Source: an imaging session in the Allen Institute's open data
# A motor cortex neuron that earns the water, dips as it arrives, then bursts again

In this session one neuron in a mouse's motor cortex controlled a water spout. The brighter the cell's activity signal, the faster the spout moved toward the mouth. One might expect such a cell to peak as the spout arrives and to grow more active with practice. This one did neither. It was in a trough when the water came, and it burst again three quarters of a second later, when it could no longer earn anything.

The cell belonged to a group that was already bursting together before the task began. That group responded at the starting tone, burst again as the spout came in, gave way to a second group when the tongue reached the spout, and returned with the water. The session shows little sign of learning. It does show how existing activity in the upper layers of motor cortex divides up the few seconds around a reward.

## The circuit and the experiment

Layer 2/3 of motor cortex combines input from sensory cortex, thalamus and frontal areas, and passes the result to the deeper layers that influence movement. Its neurons carry signals about cues and rewards as well as actions. Tying reward to one chosen cell, the conditioned neuron, asks whether the brain can find that cell and drive it. In published work with this task, mice raised the conditioned neuron's activity within tens of trials while most neighbours changed little (Daie and colleagues, 2026, a bioRxiv preprint). That study chose cells with weak responses at the start of a trial, unlike the one here.

A thirsty, three-month-old male mouse sat in a tube under a two-photon microscope focused 150 micrometres deep in primary motor cortex. The experimenter outlined 35 presumed cells, which were imaged 58 times a second for 103 seconds of rest and then for 75 trials lasting almost 15 minutes. Sixteen of the cells showed large swings in activity. The records give neither the cell type nor the mouse's earlier training. Running and pupil size were not available.

Each trial began with a tone. The conditioned neuron then had ten seconds to move the spout 7 millimetres, after which a lick released water. The mouse earned 56 rewards. From trial 13 onward the spout moved only 56% as fast for the same signal.

Activity below is fluorescence as a percentage above each cell's own baseline, taken to reflect calcium entry during firing and not corrected for light from surrounding tissue. Changes are in percentage points. Timings are good to about 0.05 seconds, and shading in the figures shows standard errors. All measurements come from this one session.

## The conditioned neuron was part of a ready-made group

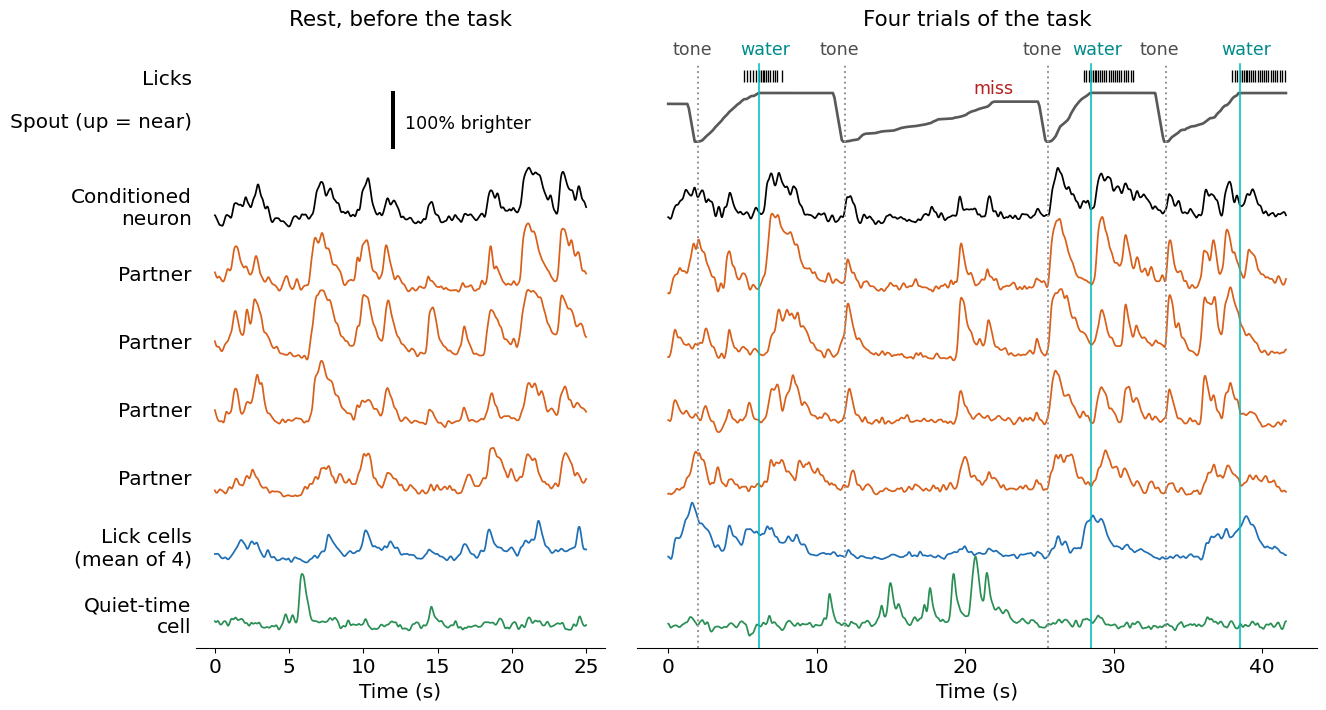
Five cells rose by more than 10 points at each of three moments: the tone, the approach of the spout and the water. They were the conditioned neuron and four partners, together called the burst cells here. They were just as closely tied before the task began. At rest the conditioned neuron correlated with each partner at 0.80 to 0.83, and during the task at 0.67 to 0.76. The partners burst about 12 times a minute at rest and 14 times a minute in the task.

The coupling reached well beyond these five. At rest 15 of the other 34 cells correlated with the conditioned neuron above 0.5, including one non-partner tied as closely as any partner. It is their responses in the task that set the burst cells apart.

The conditioned neuron did little on its own. The other 34 cells predicted 76% of its variance in held-out stretches of the task. Relationships measured only during rest still predicted 67%. Across the whole population, the pattern of which pairs were active together barely changed from rest to task (correlation 0.87).

The partners were not one cell outlined several times, since their frame-to-frame noise was independent and their responses differed in shape. A glow shared by the whole field is also an unlikely explanation, because five nearly silent outlines correlated with the conditioned neuron at only 0.00 to 0.21.

The likely mechanism is a strong common input, perhaps tied to small body movements or brief arousals and amplified by local connections. In effect, the spout was wired to the whole group.

## The burst cells respond about a tenth of a second after the tone

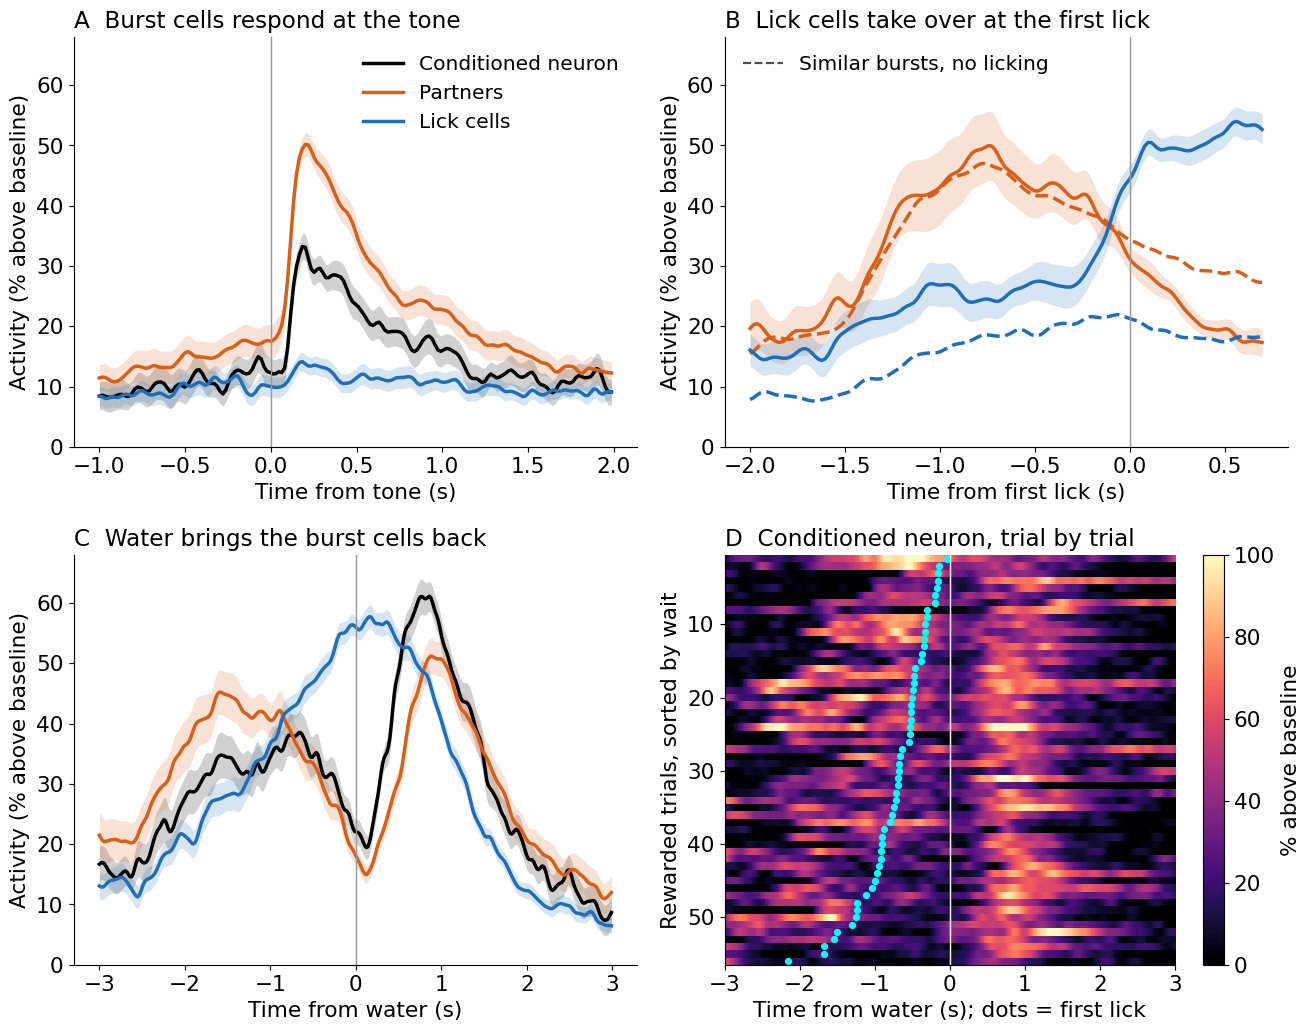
Activity rose significantly after the tone in 14 of the 35 cells, and by more than 10 points in seven (panel A). Those seven reached half their peak 0.09 to 0.14 seconds after it. The conditioned neuron rose by about 18 points and the strongest partner by nearly 50. The response did not wear off: in the partners it averaged 26 points over the first 25 tones and 27 over the last 25. Its size did not predict how quickly the trial would be completed.

A lull followed, and then bursts became steadily more likely. With the slower spout, a quiet partner group started 0.17 bursts per second between about one and three seconds into a trial, and 0.52 per second in the last three seconds. This could reflect growing expectation, recovery from the previous burst, or the whiskers sensing the spout. Elapsed time and spout distance were too closely linked to separate well.

The tone response need not be auditory in any narrow sense. The spout finished withdrawing just before the tone and set off again just after it, so its movement may contribute. In mouse visual cortex, much sound-evoked activity is predicted by the small movements that sounds provoke (Bimbard and colleagues, 2023). A quick alerting or orienting reaction would fit here too.

## A second group takes over at the first lick

On all but one rewarded trial the tongue touched the spout before water was available, typically when the spout still had 0.9 millimetres to go. The mouse then licked a dry spout for a median of 0.67 seconds, and for up to 2.1 seconds. This wait separates licking from drinking.

Four cells, the lick cells, rose sharply at the start of it (panel B). On the 30 trials with a wait of at least 0.6 seconds, they climbed from 26% to 50% while the partners fell from 44% to 20%. Three of the four rose fastest within about a tenth of a second of first contact. The conditioned neuron fell only from 32% to 26%, too little to be reliable on its own.

The two groups were not opponents in general. Away from licking they rose and fell together, with a correlation of about 0.6, and when the lick cells were strongly active the partners averaged 52%. During dry licking, with the lick cells about equally active, the partners averaged 18%.

Among the 16 strongly active cells, the larger the tone response, the more the cell tended to fall at the first lick (rank correlation −0.81). This reflects the contrast between the two groups and did not hold among the remaining seven cells. The lick cells themselves responded to the tone by 5 points or less.

Much of the partners' fall needs no inhibition. A burst is what brings the spout within reach, so the first lick tends to come as a burst is ending. Bursts of similar size and shape that were not followed by licking decayed to about 29%, more than half as far, while the lick cells stayed near 18% (dashed lines). The remaining gap arose mainly because fresh bursts were about half as common during dry licking. The simplest reading is that the burst runs its course while a separate input switches the lick cells on. Something about licking may also hold back the next burst, though nothing shows that the lick cells do this.

The input to the lick cells does not simply follow the tongue's rhythm. On 35 trials the mouse was still licking about six times a second some two seconds after the water, yet the lick cells had dropped from 57% to 15%. They may be concerned with reaching for the spout, or with anticipating water, more than with drinking it.

## Water brings the burst cells back

The conditioned neuron hit its trough about a tenth of a second after the water was released, at 19%, which was about its session average. It was halfway back up at 0.43 seconds and peaked at 61% at 0.76 seconds (panel C). It rose on 50 of the 56 rewarded trials. Eight of the 35 cells rose by more than 10 points after water, and three fell by that much.

This burst dominates the average mainly because it kept time, whereas the bursts that moved the spout were scattered (panel D). On single trials its strongest half second averaged 66%, against 63% for the strongest half second earlier in the trial, and it was the larger of the two on only 29 of 56 trials. Bursts at rest reached 65%. Water was followed by a burst of ordinary size at a dependable moment.

The burst waited for the water. For each extra second of dry licking, the conditioned neuron's rise came 0.9 seconds later (95% interval 0.7 to 1.1). It was therefore not a rebound at a fixed delay after the first burst or the first lick. The partners' timing followed the water less tightly, at 0.6 seconds per second.

Five near misses point the same way, but weakly. The spout stopped just short, and the mouse licked it and got nothing. When the water response would typically have come, the conditioned neuron averaged 32% and the partners 23%, against 47% and 39% at the same time after the first lick on rewarded trials. Neither difference is reliable with so few trials, and on four of the five the conditioned neuron did burst at some point during the dry licking.

Brain movement is an unlikely cause, although movement in depth was poorly measured. The image shifted sideways by about 3 micrometres around rewards early in the session and by less than 1 micrometre late in it. The conditioned neuron's water response was still 45 points over the last 12 rewards, and the handover to the lick cells also persisted. The nearly silent outlines varied by only about 6 points around reward.

Other work has found cue and reward responses in both excitatory and inhibitory cells of motor cortex (Lee and colleagues, 2022). Reward also recruits most VIP interneurons, inhibitory cells that mainly suppress other inhibitory cells, across the cortex (Szadai and colleagues, 2022). The burst cells' frequent, synchronous, reward-linked activity resembles that pattern, but their identity is a guess. They could equally be following the sound of the water valve, or a change in posture or mouth movement as drinking starts. Licking did speed up at that point, from 5.5 to 7.1 licks a second.

## The group is quiet after licking and active after a miss without it

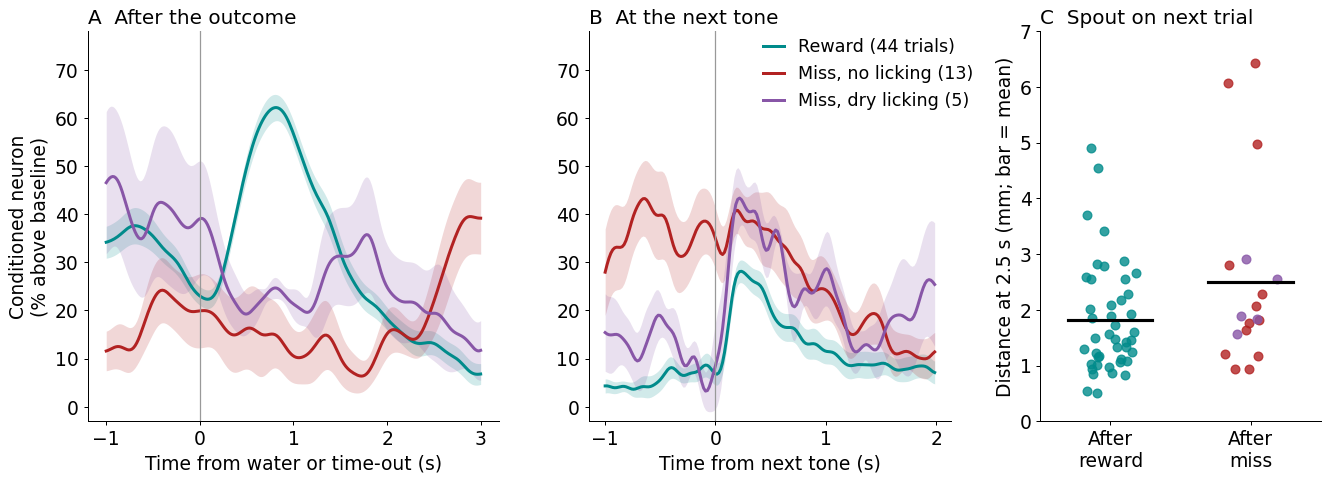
How one trial ended predicted the starting state of the next. With the slower spout, the conditioned neuron averaged 7% just before the tone if the previous trial had been rewarded, and 29% if it had been missed. The partners and the lick cells differed in the same direction.

Water itself may not be what matters. After the five near misses, when the mouse licked but got nothing, the cell was almost as quiet as after a reward, at 11% (panel B). The high level came from the 13 misses without licking, after which it averaged 36%. The tone then added only 3 points, against 18 after a reward.

Some of this could be imposed by the task, which waited for the conditioned neuron to be quiet for 0.2 seconds after rewards but not after misses. However, the difference was already present 2.4 to 3 seconds after the outcome, before that rule applied and before the spout withdrew: 10% after rewards against 27% after all misses. It survived a shuffle that allowed for misses being commoner late in the session (p < 0.03). Nor was the activity simply left over from the failed trial. After misses without licking, the cell averaged only 13% for two seconds and then climbed as fresh bursts began (panel A).

The extra activity sometimes gave the spout a head start. It had covered an average of 2.5 millimetres by 2.5 seconds into trials that followed a miss, against 1.8 after a reward, although three fast trials account for that gap (panel C). This did not translate into more rewards. The mouse succeeded on 10 of 18 trials after a miss and 33 of 44 after a reward, with no difference once time in the session was taken into account.

No error signal is needed to explain this. Bursts grow more likely as a trial wears on, and one guess is that a bout of licking, wet or dry, resets that build-up. Another is that the fresh bursts anticipate the next trial, which followed a miss at a nearly fixed delay.

## Performance fell as the cell dimmed, with little change in its activity

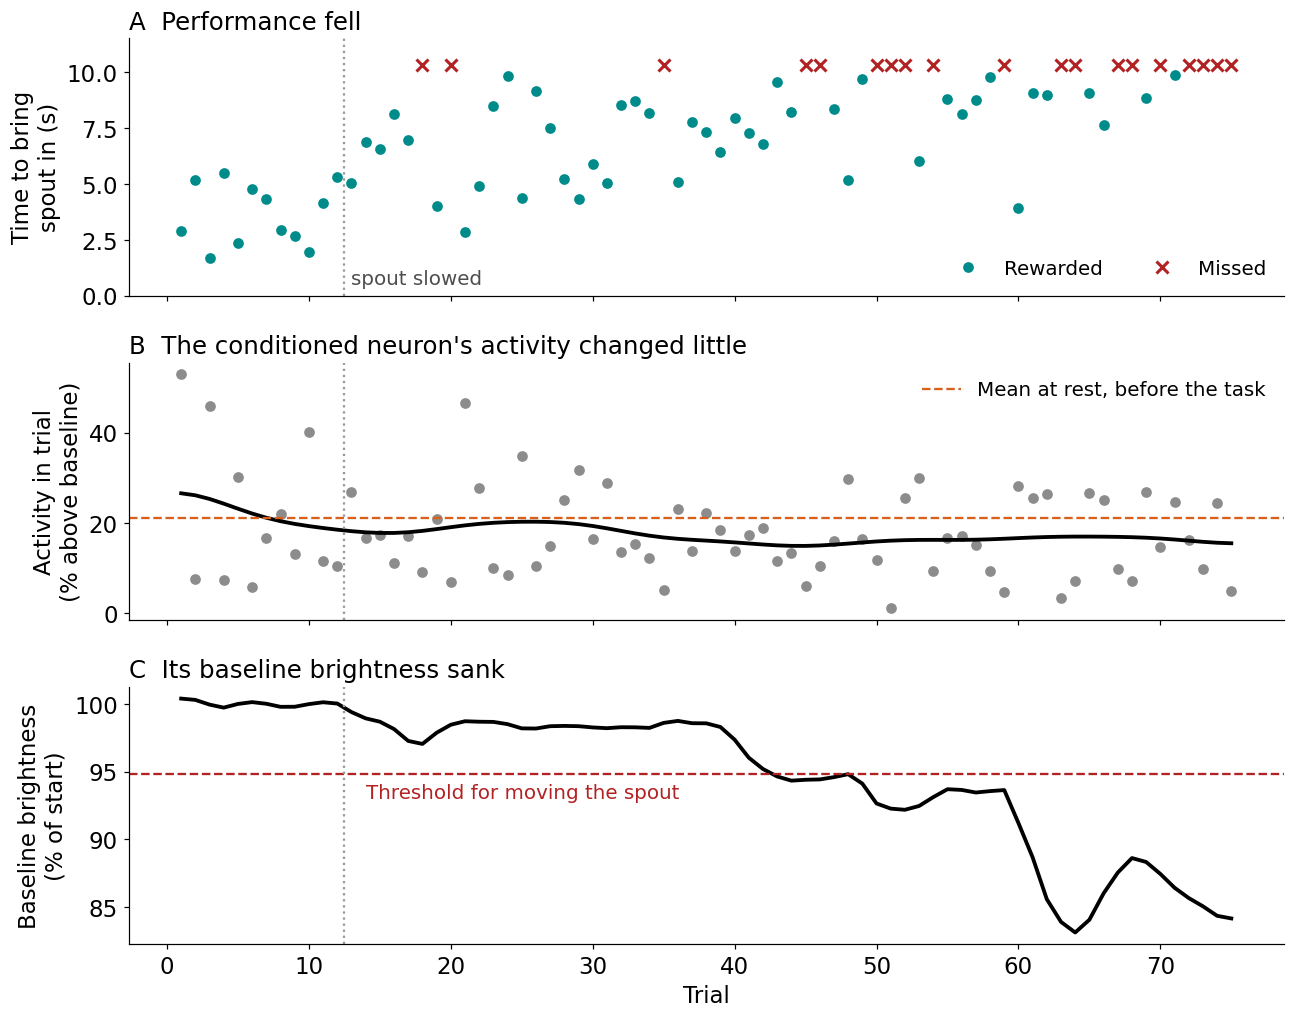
The mouse succeeded on all of the first 12 trials, in a median of 3.5 seconds. With the slower spout it succeeded on 29 of the next 32, in 7.0 seconds, and then on only 15 of the last 31. The conditioned neuron did not compensate. Pooled over all trial time, its mean activity was 17%, 16% and 15% in those three periods, compared with 21% at rest. A few short early trials ran much higher, which lifts the start of the curve in panel B.

Resting activity was in fact enough to do the task. Fed through the rule for the slower spout, 91% of ten-second stretches from the short rest recording would have earned water, in a median of 6.7 seconds. That is close to what the mouse achieved in the middle period. One measure did grow: the burst before the first lick rose from 33% on the earliest rewarded trials to 43% on the latest. But late trials needed larger bursts to succeed at all, so this is weak evidence of learning.

The late decline looks like fatigue or satiety, yet the mouse collected every reward within about 0.2 seconds of earning it. Much of the cause appears to be optical. The spout responded to raw brightness above a fixed threshold, and the cell's baseline began about 5% above that threshold. The baseline crossed below it near trial 42 and was 14% below its starting value over the last ten trials. Thirty of the 35 outlines dimmed, including the nearly silent ones, by a median of 9% across all of them. This suggests bleaching or a slow shift of the tissue.

Because the cell's average signal was so close to the threshold, this modest dimming cut the drive to the spout by a third between the middle and late periods. Restoring the earlier brightness by calculation recovers nearly all of that drive and turns 8 of the 16 late misses into successes. The other eight had too little activity even so, and the partners' bursts had thinned by about a quarter since the first period, so waning engagement may have contributed. From the mouse's side, the same neural activity was steadily buying less.

## Two cells went their own way

One cell fired when the others were quiet (green in the first figure). Of its 87 sharp events, 92% came while the burst cells and lick cells together were below their median activity. Only four fell within half a second of a lick, where chance would give about 26. Neither pattern appeared in 5,000 time shuffles. Missed trials took up 34% of trial time but held 55% of its within-trial events. It may be driven by stillness, or inhibited whenever the main groups are active. If the burst cells are inhibitory, this is how one of their targets would behave.

Another cell responded modestly on average to both tone and water, but strongly when the mouse gave up on a dry spout. Around the last lick of four of the five near misses it reached 57% to 117%, against an average of 16% at the end of rewarded licking. It also had about 25 similarly large events at other times, half of them within three seconds after water. A movement made on giving up, and on other occasions too, therefore fits better than a pure signal of missing reward. It was picked out after the fact from 35 cells and five trials, so it is only a lead.

## What this says about the circuit

In this patch of motor cortex, cells that rise and fall together at rest split into at least two groups once there is something to do. One responds at the tone and the water, and bursts on its own in between. The other is most active while the tongue works at the spout and the water is only just arriving. The split shows most clearly during less than a second of dry licking, and an average over whole trials would hide it.

The conditioned neuron sat in the first group, and its ordinary activity already earned most of the available water. One guess is that this left little pressure to learn. Another is that reward is a poor teacher for a cell that bursts with its neighbours and is in a trough when the water arrives, because nothing singles it out. One session with 35 hand-picked cells cannot decide between these, or say how common either group is in the cortex at large.

